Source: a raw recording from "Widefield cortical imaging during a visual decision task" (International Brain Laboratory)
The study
Head-fixed mice turn a wheel to report the side of a grating of varying contrast while calcium-dependent fluorescence of the dorsal cortex is imaged widefield. This is one of several such excerpts from different mice and days, not chosen for what it shows; it may be uneventful.

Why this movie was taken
To record cortical activity during the task. Left panel: fluorescence under 470 nm light. Right panel: change from the excerpt's own mean (mid-grey none, white +6%, black -6%), not corrected for blood flow, so changes may be calcium or haemodynamic. 417 frames, 0 to 40.0 s, about 0.1 s apart; one contrast throughout. Indicator, mouse line, scale and orientation are not recorded, so image left/right cannot be matched to grating side. Trials (grating onset, side, contrast; outcome time): 0.8 s right 6.25%, error 1.4; 5.1 right 25%, reward 5.4; 7.9 left 25%, reward 9.8; 12.5 left 6.25%, reward 13.3; 15.9 left 12.5%, reward 16.5; 19.3 left 0%, reward 19.9; 22.4 right 6.25%, error 23.2; 27.1 left 0%, reward 27.6; 30.3 right 25%, reward 30.9; 33.5 right 0%, error 33.9; 37.5 left 100%, reward 38.1.

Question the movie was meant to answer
Does cortical fluorescence change over the excerpt, where and when, and is any change related to gratings or outcomes?

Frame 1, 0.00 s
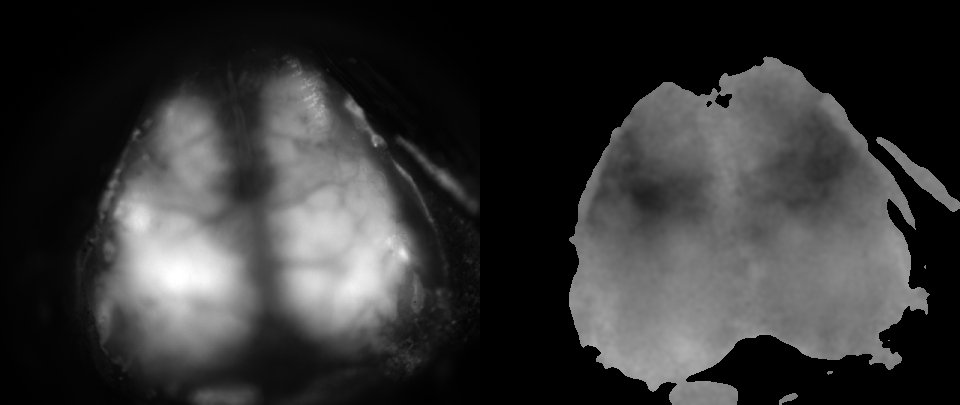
The dorsal cortex of a head-fixed mouse works here as a set of linked areas. In mice generally, visual areas lie posteriorly, retrosplenial cortex flanks the posterior midline, somatosensory cortex lies laterally and motor cortex anteriorly, with callosal axons coupling the hemispheres. A grating should drive visual cortex opposite its side, while wheel turning and licking recruit somatomotor areas, often bilaterally. When neurons fire, calcium enters and the indicator brightens, pooled over many cell bodies and processes; dilating vessels then bring blood that absorbs light and can darken the same tissue over the next seconds. The task tests whether activity follows gratings, choices or outcomes.

Both hemispheres are visible, separated by the dark sagittal sinus and crossed by surface vessels; the narrower end is probably frontal. About 0.8 s before the first grating, paired anterolateral territories sit below their excerpt mean, most strongly in one hemisphere, while posterior cortex is close to its mean or slightly above. The rough mirror symmetry suggests a shared bilateral state in what is probably somatomotor cortex, perhaps because the limbs are still: this task normally requires a quiet wheel before each grating. Blood absorption after earlier activity could produce the same deficit, and one frame cannot separate them.

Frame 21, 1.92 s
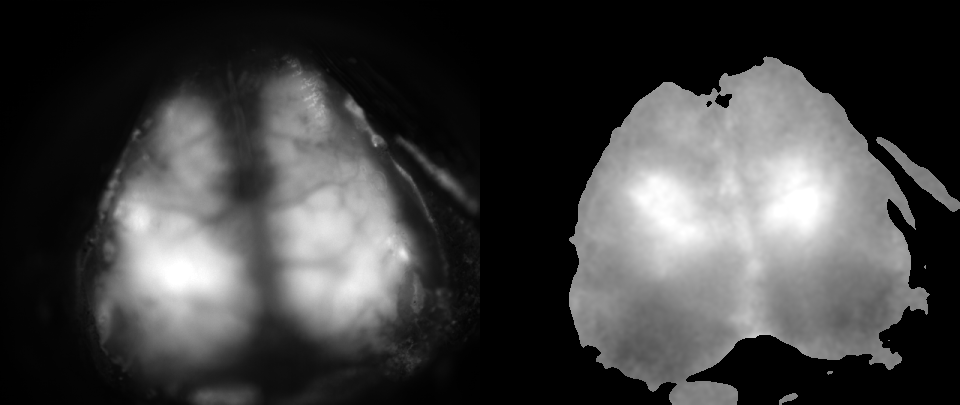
Somatomotor cortex swings from below its mean to strong bilateral activation as the mouse makes its choice. The paired anterolateral territories stay low through 0.77 s, start rising by about 0.96 s and are halfway up by about 1.06 s, so the error signal at 1.4 s cannot have started them. They exceed their mean by about 6% by 1.63 s and remain bright, slightly smaller, at 1.92 s. So rapid a rise favours calcium entry over a slow blood change. Driving and sensing the wheel turn probably recruits both hemispheres; medial central cortex stands out most near 1.9 s, where body movement or a reaction to the error could add.

The sagittal sinus brightens with them: absent at 0.67 s, intense from 0.96 to 1.44 s, weaker from 1.54 s. It and its side branches gain more light than the cortex beside them, while the surroundings of the brain gain almost none, so neither retrosplenial firing nor stray light fits. Blood squeezed from the sinus, or a slight brain movement, as the mouse moves is likelier; in running mice the veins draining to this sinus lose blood early after movement starts (PMC11931294).

Posterior, probably visual, cortex is below its mean on both sides. That dimming began before the grating, and no one-sided response to the faint stimulus is evident.

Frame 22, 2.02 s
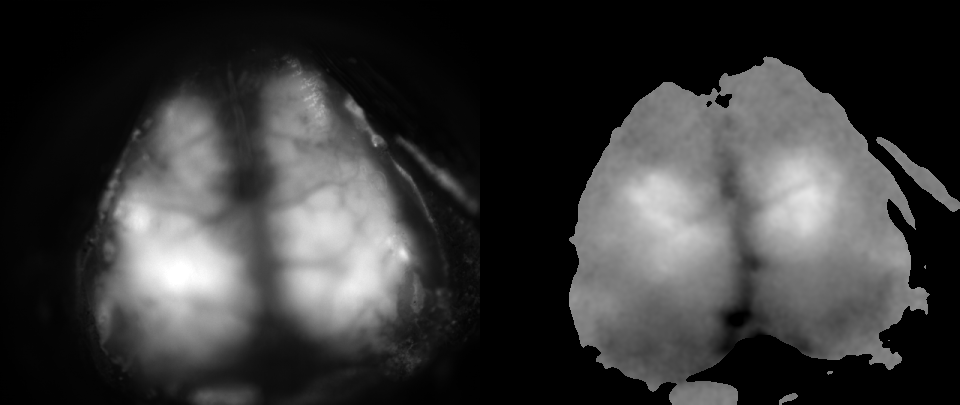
Somatomotor cortex remains active on both sides about 0.6 s after the error, but its paired anterolateral territories are less bright than at 1.92 s. Neuronal firing there may be easing as the movement ends, with calcium being cleared and the indicator dimming, though 0.1 s is too short to call this a decline.

The abrupt change is at the midline, which flips from above its mean to well below it in a single frame. The deficit follows the sagittal sinus and is deepest in a small posterior spot, and vessels crossing the active territories also stand out darker. Retrosplenial neurons would not trace the vessels, and active dilation takes longer than this. A pressure change that lets blood refill the sinus, or a small brain shift, as the mouse stops moving fits better. Part of the dimming in nearby cortex probably comes with it.

Posterior, probably visual, cortex stays mildly below its mean on both sides, with no clear one-sided response.

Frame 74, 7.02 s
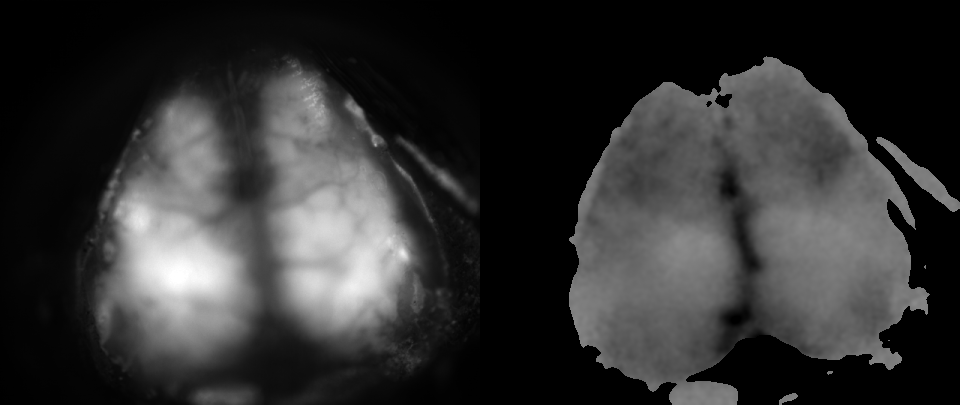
Somatomotor cortex swings from activation to suppression, then activates again as the mouse answers. Its paired territories drop below their mean by 2.88 s and are still low at 3.65 s, in nearly the same places that had been bright. Fading calcium explains the fall; the lingering deficit may be reduced firing as the limbs quieten, or blood drawn in by the earlier activity. It only partly eases by 4.52 s.

Posterolateral, probably visual, cortex brightens on both sides at 4.52 s, more in one hemisphere. The 25% grating comes at 5.1 s, so this is spontaneous or state-related activity, not a grating response.

The somatomotor rise begins between 5.29 and 5.38 s, too close to the 5.4 s reward for the two to be separated, though wheel turning must come before the reward. Broad anterolateral bands come first; by 5.96 s compact foci lie more medially and posteriorly on both sides, while the sinus is near its mean, so calcium explains them. Licking or body movement may drive this shift. The foci have nearly faded by 7.02 s, while anterior cortex dims.

The sagittal sinus flares again from 5.29 s and collapses by 5.87 s, together with the activation. It probably reflects blood displaced from the sinus, or brain movement, during the choice.

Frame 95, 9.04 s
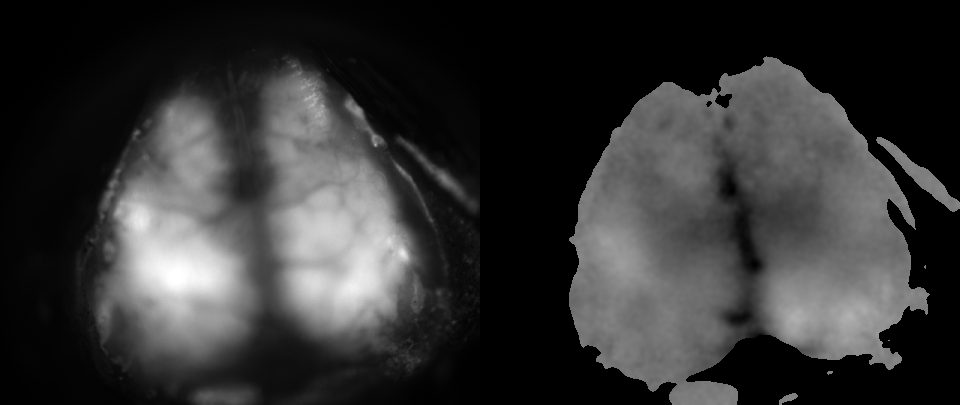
Posterior, probably visual, cortex becomes active in one hemisphere while the left 25% grating is on and the mouse has not yet answered. Little asymmetry is evident at 8.08 or 8.37 s; the patch appears by 8.65 s and is clearly brighter at 9.04 s, about 1.1 s after onset. Mouse visual cortex normally responds within roughly 0.1 s, so this is late for a first sensory response. Sustained or attention-related firing is possible, but so is spontaneous activity, since posterior cortex also brightened unevenly before the previous grating.

Anterolateral, probably motor, cortex dips further by 7.31 s and returns near its mean by 8.08 s. Medial central cortex then dims on both sides while lateral cortex brightens mildly, suggesting a shift between areas; lower firing or more blood could explain the dimming.

The sagittal sinus stays 4–6% below its mean for the first 1.1 s of this grating, without a flare. Grating onset alone therefore does not brighten it, which suits a blood or movement signal tied to the mouse's turn, here still to come.

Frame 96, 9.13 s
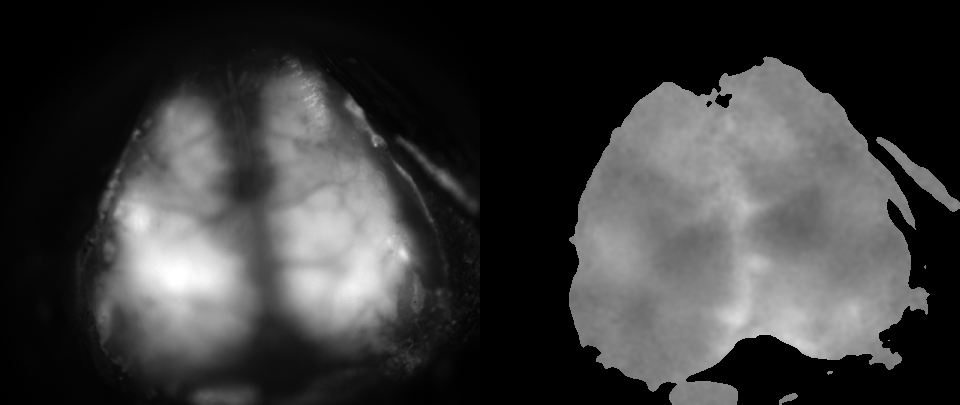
Somatomotor and visual cortex keep much the same activity pattern while the mouse still has the left grating before it, about 0.7 s before the reward. The paired medial central territories remain below their mean on both sides, and the posterior, probably visual, patch stays bright in the same hemisphere, though it stands out less from its surroundings. Medial anterior cortex brightens slightly on both sides, perhaps as movement is prepared, but the midline brightens in the same frame and could spill into it.

The sagittal sinus flips from about 5% below its mean to 2% above within 0.1 s, along its whole length and in its posterior spots. Calcium in neurons beside it would not trace a vessel, and active dilation or constriction is usually slower. A sudden pressure change that empties the sinus, or a brain shift, as the mouse tenses or starts to turn fits better.

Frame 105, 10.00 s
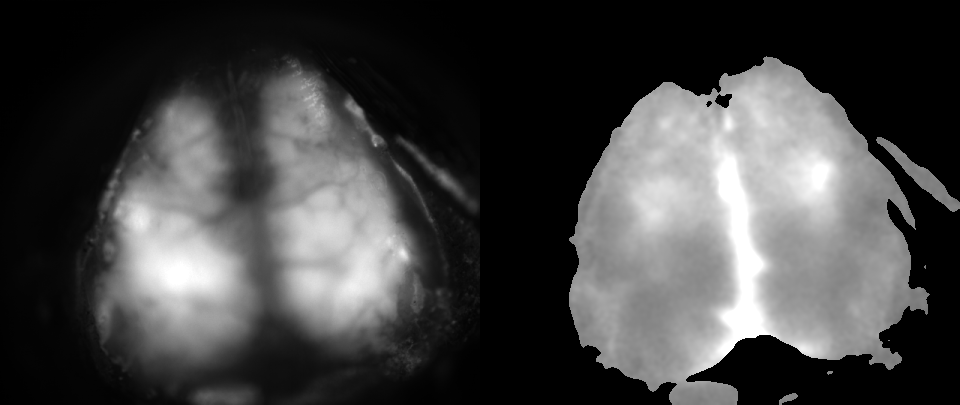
Somatomotor cortex switches on before the reward, first in one hemisphere and then in both. A focus in the anterolateral, probably motor, cortex is already visible at 9.42 s, about 0.4 s before the outcome, although the surrounding cortex and midline are dimmer then; added light therefore cannot explain it. It strengthens through 9.71 s, while its partner rises weakly from 9.62 s and becomes clear by 10.00 s. Reward cannot have started this activity. Neurons driving or sensing the wheel turn probably did, and licking or reward may help recruit the second side.

The leading focus shares a hemisphere with the posterior, probably visual, patch, which fades by 9.81 to 10.00 s. That order would suit a passage from seeing to acting, but one trial cannot show a link. Medial central cortex stays relatively dim.

The sagittal sinus dips at 9.42 s, then flares far more strongly around and just after reward, so the flare is not confined to the period before the outcome.

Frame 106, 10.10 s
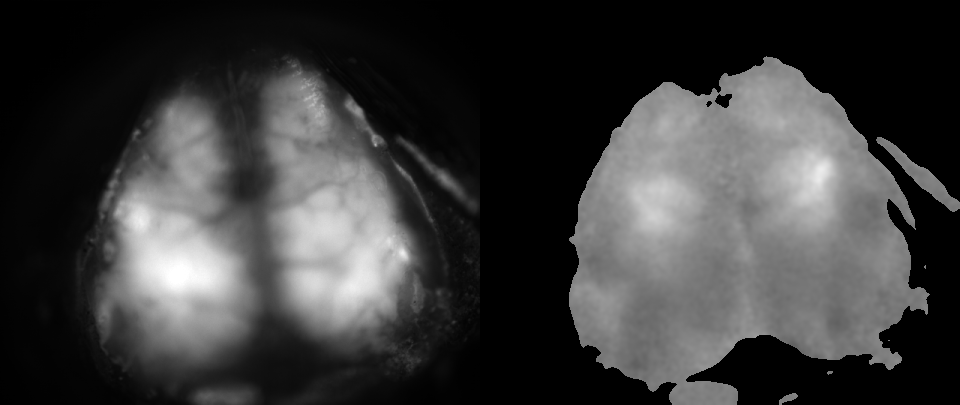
Somatomotor cortex is now active on both sides about 0.3 s after the reward, and the later-starting hemisphere is catching up. Its focus dims slightly in absolute terms, but much less than the fall at the midline, so it stands out more clearly and over a wider area than at 10.00 s; a field-wide signal riding on top at that moment had partly hidden it. In the leading hemisphere the peak softens slightly, while a broader active zone stands out medial and posterior to it. Neurons in neighbouring limb or motor territories may be joining as the mouse finishes its turn and begins to lick. Callosal coupling or shared movement feedback could recruit the second side; this recording cannot tell which.

The sagittal sinus falls from an intense flare to near its mean within 0.1 s, and most cortex dims slightly with it. The sinus refilling as pressure drops, or the brain settling back, would darken vessels first and nearby tissue less. The paired foci outlast that step, which strengthens the calcium reading. Posterior, probably visual, cortex shows no new response to the reward.

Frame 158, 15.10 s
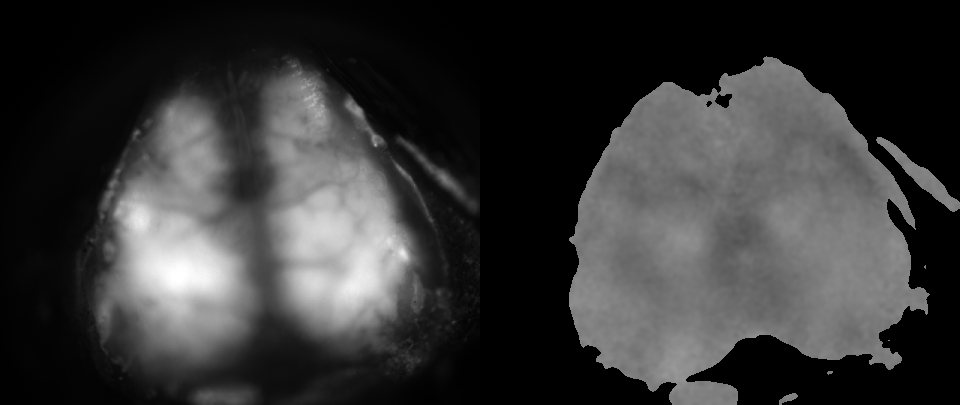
Somatomotor cortex completes another cycle: activation, a below-mean phase, then renewed bilateral activation in two waves around the next choice. By 10.96 s its foci are gone, and at 11.73 s anterior cortex is well below its mean. Dark vessel-like streaks in one former focus favour a contribution from blood arriving 1–2 s after activity, although reduced firing during quiet may add to it.

Posterior, probably visual, cortex is relatively bright on both sides by 11.73 s, before the faint grating at 12.5 s. As before the 5.1 s grating, this probably reflects a waiting or alert state rather than a sensory response.

The somatomotor rise is under way by about 13.0 s, before the 13.3 s reward, and a compact focus shows in one hemisphere by 13.27 s; wheel turning is the likely driver. A second, stronger wave peaks on both sides at about 14.6 s, 1.3 s after reward, more medially and posteriorly, when medial central cortex stands nearly 5% above the rest. It is still vivid at 14.71 s with the sinus at its mean, so calcium explains it; continued licking or a change of posture may engage neighbouring territories. It has nearly faded at 15.10 s.

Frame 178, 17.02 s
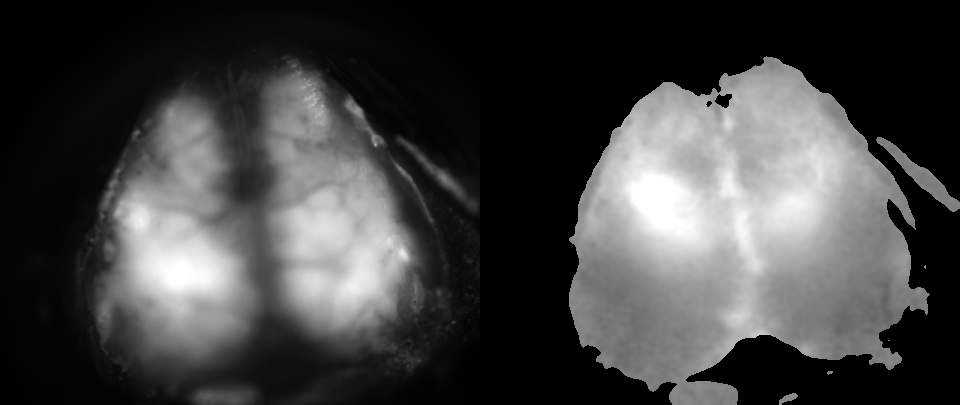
Somatomotor cortex drops below its mean on both sides before the grating, then activates strongly around the next reward. The paired dip appears between 15.10 and 15.38 s, faster than blood volume usually changes, so falling activity as the limbs quieten probably contributes. It eases by 16.06 s.

The anterolateral territories then climb relative to the rest of the cortex, from about 1.6% below it at grating onset to 1.5% above it by 16.44 s. This precedes the 16.5 s reward, so the wheel turn is the likely trigger. A distinct focus sharpens out of this broad gain by 16.73 s in one hemisphere. By 17.02 s it is larger and brighter, and its weaker partner is clear; licking or reward could help sustain both. The sinus flares through the same period, probably as blood is displaced by the movement.

A posterolateral strip, perhaps whisker or visual cortex, brightens in one hemisphere by 15.58 s, before the 15.9 s grating, and fades by 16.35 s. It is therefore not a grating response; no separate one is evident, and posterior cortex ends slightly low.

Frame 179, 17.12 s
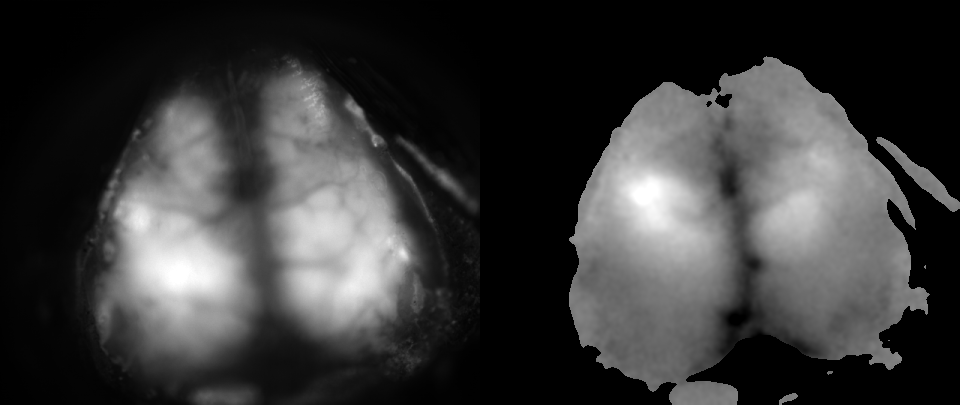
Somatomotor cortex stays active on both sides about 0.6 s after the reward, and activity in the leading hemisphere shows no clear decline yet. Its bright core contracts to a small anterolateral spot, but most of the cortex dims in the same frame; relative to that, the core stands out slightly more than at 17.02 s, and its medial part holds steady. Neurons there are probably still firing, or their calcium is not yet cleared. The partner territory also dims with the field and stands out as a broad patch reaching medially and posteriorly, so neighbouring limb or trunk neurons may still be engaged as the mouse moves or licks.

The sagittal sinus flips from above its mean to far below it, deepest in the same posterior spots as before, and the cortex nearest it loses most. Blood refilling the sinus as pressure drops, or a brain shift, fits this better than a change in firing, so some of the brightness at 17.02 s was probably not calcium. Posterior, probably visual, cortex shows no distinct response.

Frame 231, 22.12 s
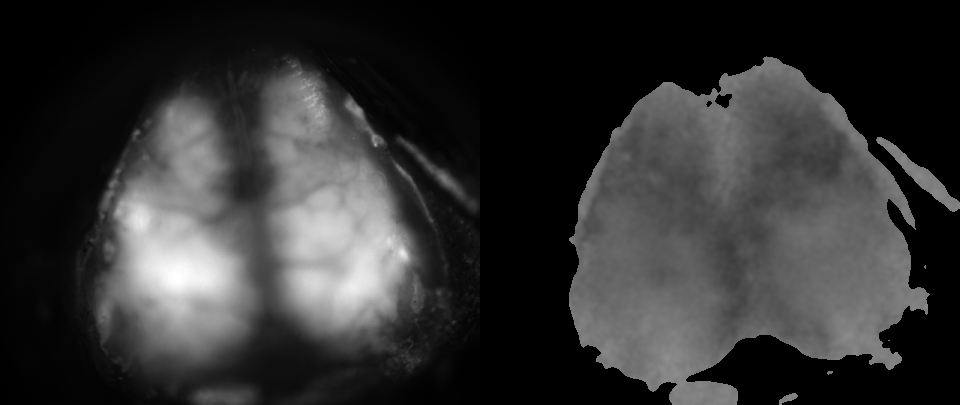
Somatomotor cortex activates again with no visible grating to drive it, and each reward in this stretch is followed by a second wave. The first foci are gone by 17.60 s, but medial central cortex brightens vividly on both sides at 18.27 s, 1.8 s after reward, more in one hemisphere and with the sinus near its mean. The same happens at about 21.5–21.7 s, 1.6–1.8 s after the 19.9 s reward. Calcium, not vessel signal, explains these foci; a movement after drinking, perhaps of limbs or trunk, is a likely cause, but no behaviour is shown.

Between the waves, anterior cortex is low by 18.75 s, and medial central cortex reaches about 5% below its mean on both sides near 19.4 s, around the start of the zero-contrast trial. Lower firing while the limbs are held still is likely; blood remains possible.

Anterolateral cortex rises from about 19.6–19.7 s, before the 19.9 s reward, and by 20.48 s anterolateral and medial central cortex are bright bilaterally, so a turn needs no grating to recruit them. The sinus flares strongly in the same trial. With no grating on screen, and almost no brightening outside the brain, a movement-linked loss of sinus blood or a brain shift fits best. Before the next grating, the cortex is again low.

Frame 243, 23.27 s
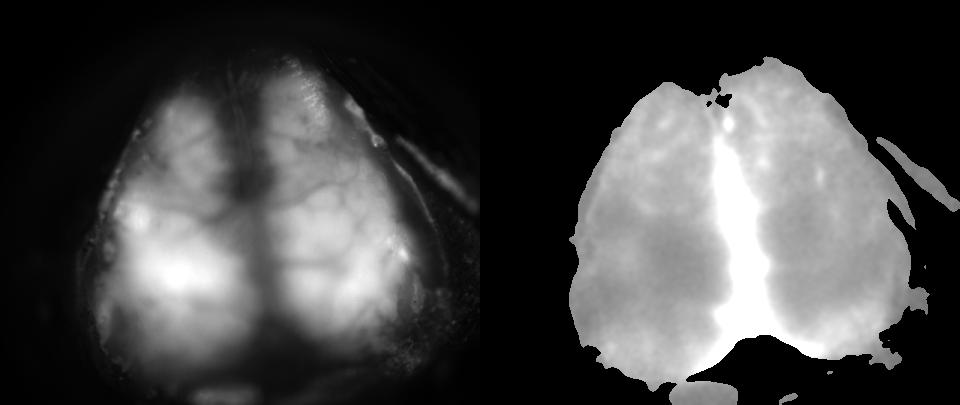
Somatomotor cortex falls quiet on both sides around the faint right grating, then recovers toward its mean by the error. Its paired dip is taking shape at 22.31 s, just before the 22.4 s onset, deepens by 22.50 s and lasts through 22.88 s. The grating therefore did not start it; lower firing while the limbs are held still is likely, and the speed fits this better than a blood change alone. The dip keeps its shape while the sinus flickers, so it is not just a vessel signal. It is shallow at 23.08 s and hard to see at 23.27 s; the recovery begins before the 23.2 s error, probably with the turn, though the sinus flare exaggerates it.

A small posterolateral, probably visual, patch brightens in one hemisphere, clear by 22.50 s and stronger at 22.88 s. This timing could suit a grating response, but a hint at 22.31 s and similar earlier pre-grating brightening make spontaneous or alert-state activity equally possible.

The intense sinus flare at 23.27 s includes side vessels and edges, and probably reflects displaced blood or brain movement during the turn; no distinct error-related focus has appeared yet.

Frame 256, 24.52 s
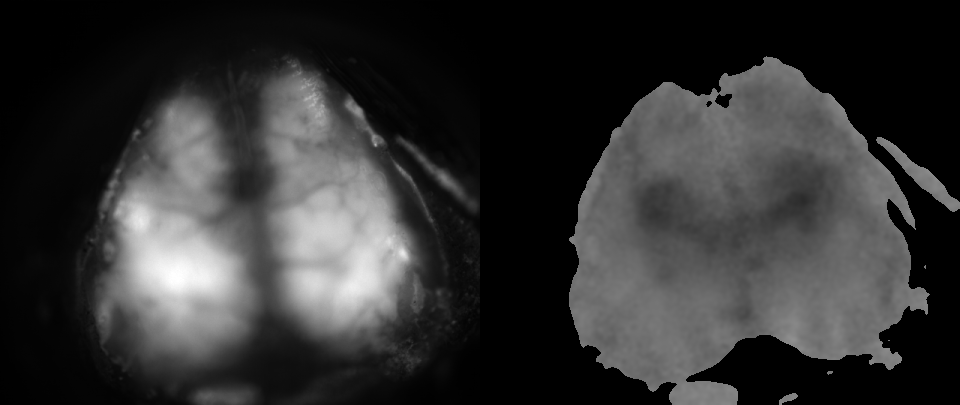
Somatomotor cortex activates weakly after the error, then drops well below its mean on both sides. At 23.46 and 23.65 s, about 0.3–0.4 s after the outcome, a modest band brightens in one hemisphere, running from lateral to medial, with a fainter partner. The sagittal sinus is dark by then, so added light cannot explain the band; calcium from finishing the turn or reacting to the error is likely. It is much weaker than after the first error, so an error alone does not set the response size; how much the mouse moves may matter more.

The band fades by 23.85 s. Paired dips are faint by 24.33 s and deep by 24.52 s, joined across medial cortex and overlapping the earlier band. Their sharp deepening within 0.2 s suggests falling activity as the limbs quieten, although blood arriving about 1 s after activity, and slight general dimming, may add. Posterior, probably visual, cortex shows no lasting response.

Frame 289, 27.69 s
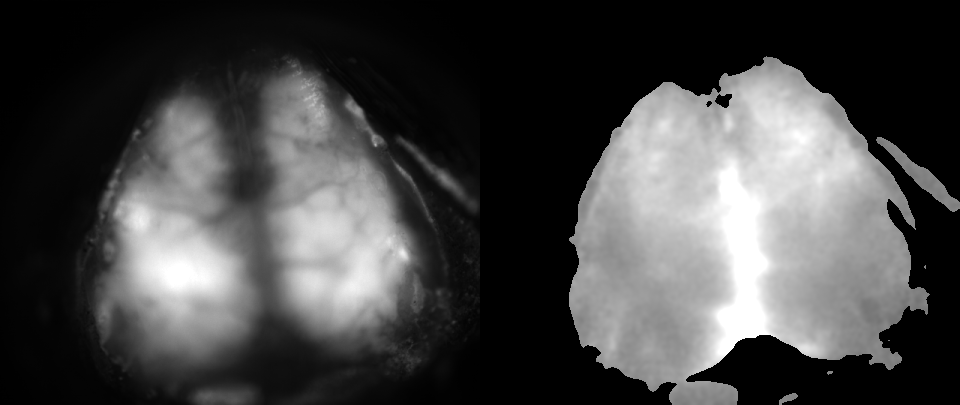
Somatomotor cortex sinks into its deepest suppression so far, then recovers before the next trial begins. The paired dips shift anterolaterally after 25.00 s and exceed 6% below the mean at 26.15 s, about 3 s after the error. They follow only weak activation, so blood drawn by that activity is unlikely to explain their full depth, although patchy, streaked edges suggest some vascular contribution. Nearly half of the deficit is gone by 26.63 s and all of it by 26.92 s; this speed favours neurons resuming firing. Recovery precedes the 27.1 s onset, when the wheel should normally be quiet, so stillness alone does not set these levels.

Retrosplenial cortex, on both sides of the posterior midline, brightens abruptly at 26.35 s to 2–3% above its mean while the sinus is only near its own, then returns weakly at 26.83–27.02 s beside a dark sinus. A vessel signal would be strongest in the sinus, so brief bilateral firing is likely, just as somatomotor cortex starts to recover; an arousal change could link them.

Posterolateral, probably visual, cortex is low on both sides by 26.63 s and still low at 27.12 s, so brightening before a trial is not consistent.

Anterior cortex is already slightly bright at 27.12 s while the sinus is dark, which supports calcium before reward. By 27.69 s both sides brighten diffusely, probably with movement, but the sinus flare inflates the gain.

